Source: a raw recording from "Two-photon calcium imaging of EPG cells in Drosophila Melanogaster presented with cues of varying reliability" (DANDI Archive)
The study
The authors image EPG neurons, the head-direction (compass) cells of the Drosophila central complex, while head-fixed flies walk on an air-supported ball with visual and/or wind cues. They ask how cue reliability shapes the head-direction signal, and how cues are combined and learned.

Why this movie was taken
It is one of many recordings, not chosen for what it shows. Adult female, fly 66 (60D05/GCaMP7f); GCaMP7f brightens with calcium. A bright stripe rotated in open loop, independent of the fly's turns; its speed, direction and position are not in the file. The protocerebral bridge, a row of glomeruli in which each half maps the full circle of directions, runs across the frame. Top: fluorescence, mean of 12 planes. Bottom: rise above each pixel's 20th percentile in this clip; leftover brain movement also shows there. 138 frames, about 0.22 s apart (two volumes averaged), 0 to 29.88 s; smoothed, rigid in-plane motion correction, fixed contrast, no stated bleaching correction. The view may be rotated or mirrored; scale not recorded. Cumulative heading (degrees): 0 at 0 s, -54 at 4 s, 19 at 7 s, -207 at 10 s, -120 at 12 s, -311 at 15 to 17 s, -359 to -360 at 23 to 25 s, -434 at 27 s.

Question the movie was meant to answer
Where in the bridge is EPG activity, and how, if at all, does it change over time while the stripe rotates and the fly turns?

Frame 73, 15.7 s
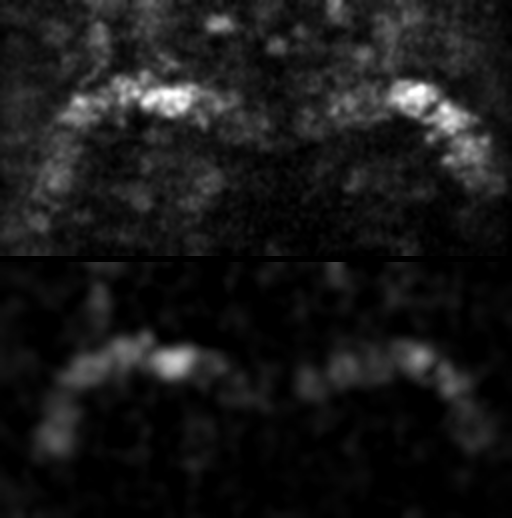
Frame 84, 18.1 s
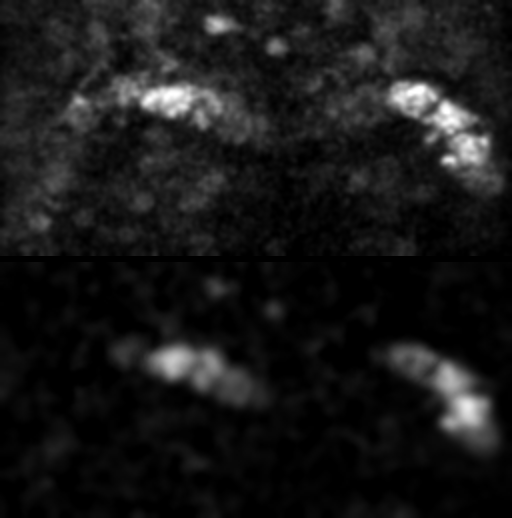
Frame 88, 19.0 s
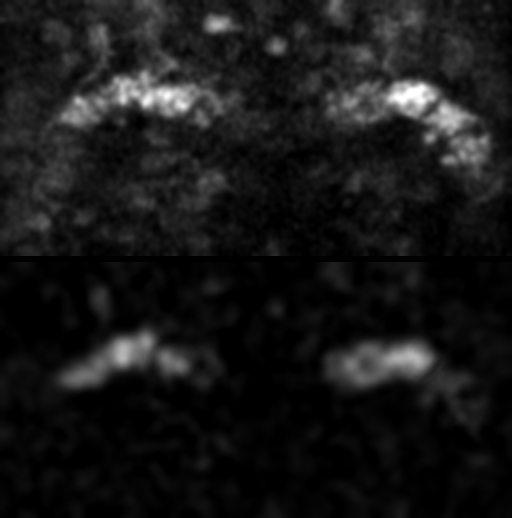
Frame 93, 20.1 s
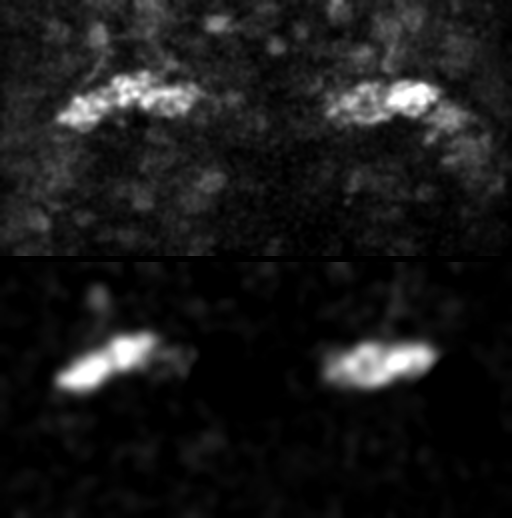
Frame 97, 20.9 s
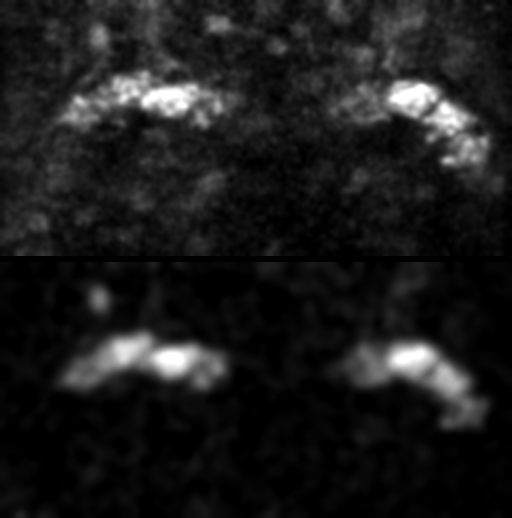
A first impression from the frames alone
Two modes of bump travel: a dim, broad cross-fade earlier, and a bright slide that keeps its amplitude later. Seen: in the transits near 15.7 and 18.8-19.0 s the old peak fades, weak activity covers both old and new positions, and the new peak then grows. In the transits near 20.9-21.2, 23.6-23.8 and 26.4 s the mid-half glomeruli are bright while the bump passes. At 26.4 s the second half's mid glomerulus is among the brightest seen. This weakens the earlier generalisation that the bump dims in transit. Known: ring-attractor models allow either sliding (asymmetric drive to neighbours) or jumping (strong distant input with inhibition). Inference: the first mode may be a visual input replacing one position with another, and the second a velocity-like push. Faster movement blurred by sensor lag could also make some transits look dim.

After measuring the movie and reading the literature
Dim and bright compass shifts: speed only partly explains
In one fly, two faster shifts of the compass signal looked dimmer than three slower, later ones; shifts across six recordings tend to be dimmer when faster, but the data can neither show two separate kinds of shift nor exclude them.

EPG neurons hold the fly's compass as a bump of activity, seen as two co-moving peaks in the protocerebral bridge. The first reader saw it cross the middle of each half dimly twice (15.7, 18.9 s) and brightly three times (20.9, 23.5, 26.5 s), and proposed two modes.

What cannot be settled comes first. Stripe position is missing, so a visual drive is untested. The test for two populations is too weak: with 79 transits and their scatter, a gap of 0.2 would be detected in 5 of 100 simulations. I therefore do not claim a demonstrated continuum.

The brightness contrast is seen in this movie. In-between glomeruli reach 145-194 raw units in the two early transits and 236-277 in the three late ones, and row-normalised ratios are 0.74-0.79 against 0.93-0.99. It depends on normalisation: in ΔF/F the late three also dip, to 0.61-0.69, no brighter than T2 (0.67). Early transits are not broader, and fade or slide does not follow dim or bright in two of five.

Speed explains part. Amplitude ratio falls with speed in this movie (rho -0.78, n=12) and, more weakly, in the other five pooled (rho -0.31, n=67); it is significant separately in two of five. But below 210 deg/s the others show no row-normalised fall (rho 0.05, n=28), so speed does not account for the 18.9-s transit. Deconvolving leaves the contrast (0.69-0.70 against 0.90-1.02 at 0.5 s), so blur alone is unlikely. Against the others' speed curve, six of eight earlier transits here lie low and four of four late ones high, all T1-T5 within one sd. With vector strength rising through the clip, a slow change in bump strength is a plausible second part; its cause is untested.

Turning does not sort the groups: heading was flat during the dim 15.7-s shift and the bright 23.5-s one.

Processing could contribute. Two-volume averaging and smoothing smear rapid shifts, a 12-plane mean hides depth, and a 30-s clip sets the baseline. Bright spots outside the bridge anticorrelate with bump height, but do not sort with the five transits, and in-plane shift is at most 0.2 px.

Sliding and jumping of this bump are in print; the nearest paper opened places the switch near 90 deg. EPG amplitude was reported to rise with self-turning. The source passages read do not describe transits, and its open-loop panels were not viewable. The contrast is real, small in number and probably ordinary.

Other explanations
1. Two genuine modes in amplitude, of any cause: about 20%. FOR: T1/T2 deficit survives deconvolution. AGAINST: only 2 dim events here, fade/slide does not match dim/bright, no replication; power is low.

2. Visual jump versus velocity-driven slide, the reader's cause: about 8%. FOR: T1 (167 deg) occurred with heading constant at -311 from 15 to 17 s. AGAINST: bright T4 (104 deg) also occurred with heading flat at -359 to -360, and T3 began with it flat (-325 to -327), though a 62-deg turn followed by 22 s; T5 spans -359 to -434 (record). Heading is sampled only each second. Stripe position is absent, so the visual half is untested.

3. Calcium blur alone: about 10%. Deconvolution argues against it, with an assumed time constant.

4. Residual axial motion or focus, about 7%. Bright non-bridge spots are anticorrelated with bump height (rho -0.35 and -0.30) and fell from 611 and 450 to roughly 300-380 and 200-280 units. But they do not sort with dimness: T1 315, T2 378, T3 276, T4 377, T5 256; in-plane shift is at most 0.2 px at all five. The 12-plane mean prevents a direct depth check.

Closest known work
PMC9286743 (opened), nearest: a fly-compass model whose bump shifts smoothly for small displacements and jumps beyond about 90 deg, the new peak emerging before the old disappears; it says this matches fly experiments (citing Seelig and Jayaraman 2015, Kim et al. 2017, not opened). Same: both modes, same neurons. Differs: sorted by shift size, imposed input. Our T1-T5 (97-167 deg) all exceed about 90 deg.

PMC5306390 (opened): lists sliding or jumping to a moved stimulus as known EPG behaviour and models both; no calcium amplitude in transit.

PMC5440168 (opened): EPG peak rises with the fly's own turning speed, width flat. Opposite sign to our trend, but a different variable (self-turning, not bump speed in open loop).

PMC10060160 (opened): mouse head-direction network gain changes at cue shifts and predicts fast or slow realignment. Different animal and protocol.

Left as new: only a weak dimmer-when-faster trend within open-loop transits, not established as biology.

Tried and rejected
- Two clusters in residual and overshoot: one Gaussian preferred, but power check shows the residual test could miss a 0.2-0.3 gap.
- Deconvolution at tau 0.3, 0.5, 0.7 s in three normalisations: pooled trend persists (rho -0.24 to -0.42); T1's deficit vanishes only in raw ΔF at 0.7 s (1.04); T2 stays at 0.52-0.72 in all nine.
- Mixture fits: dim/bright not matched; simulation shows fast 95-deg slides resemble mixtures.
- Row gains retaken leaving out the transit and from the same fly's other movie.
- Width: no correlation with speed in main (rho 0.01).
- Shift size as alternative predictor: rho -0.28, p=0.011, n=79, confounded with speed.
- Motion checks, a check. Two scripts failed and were rerun.

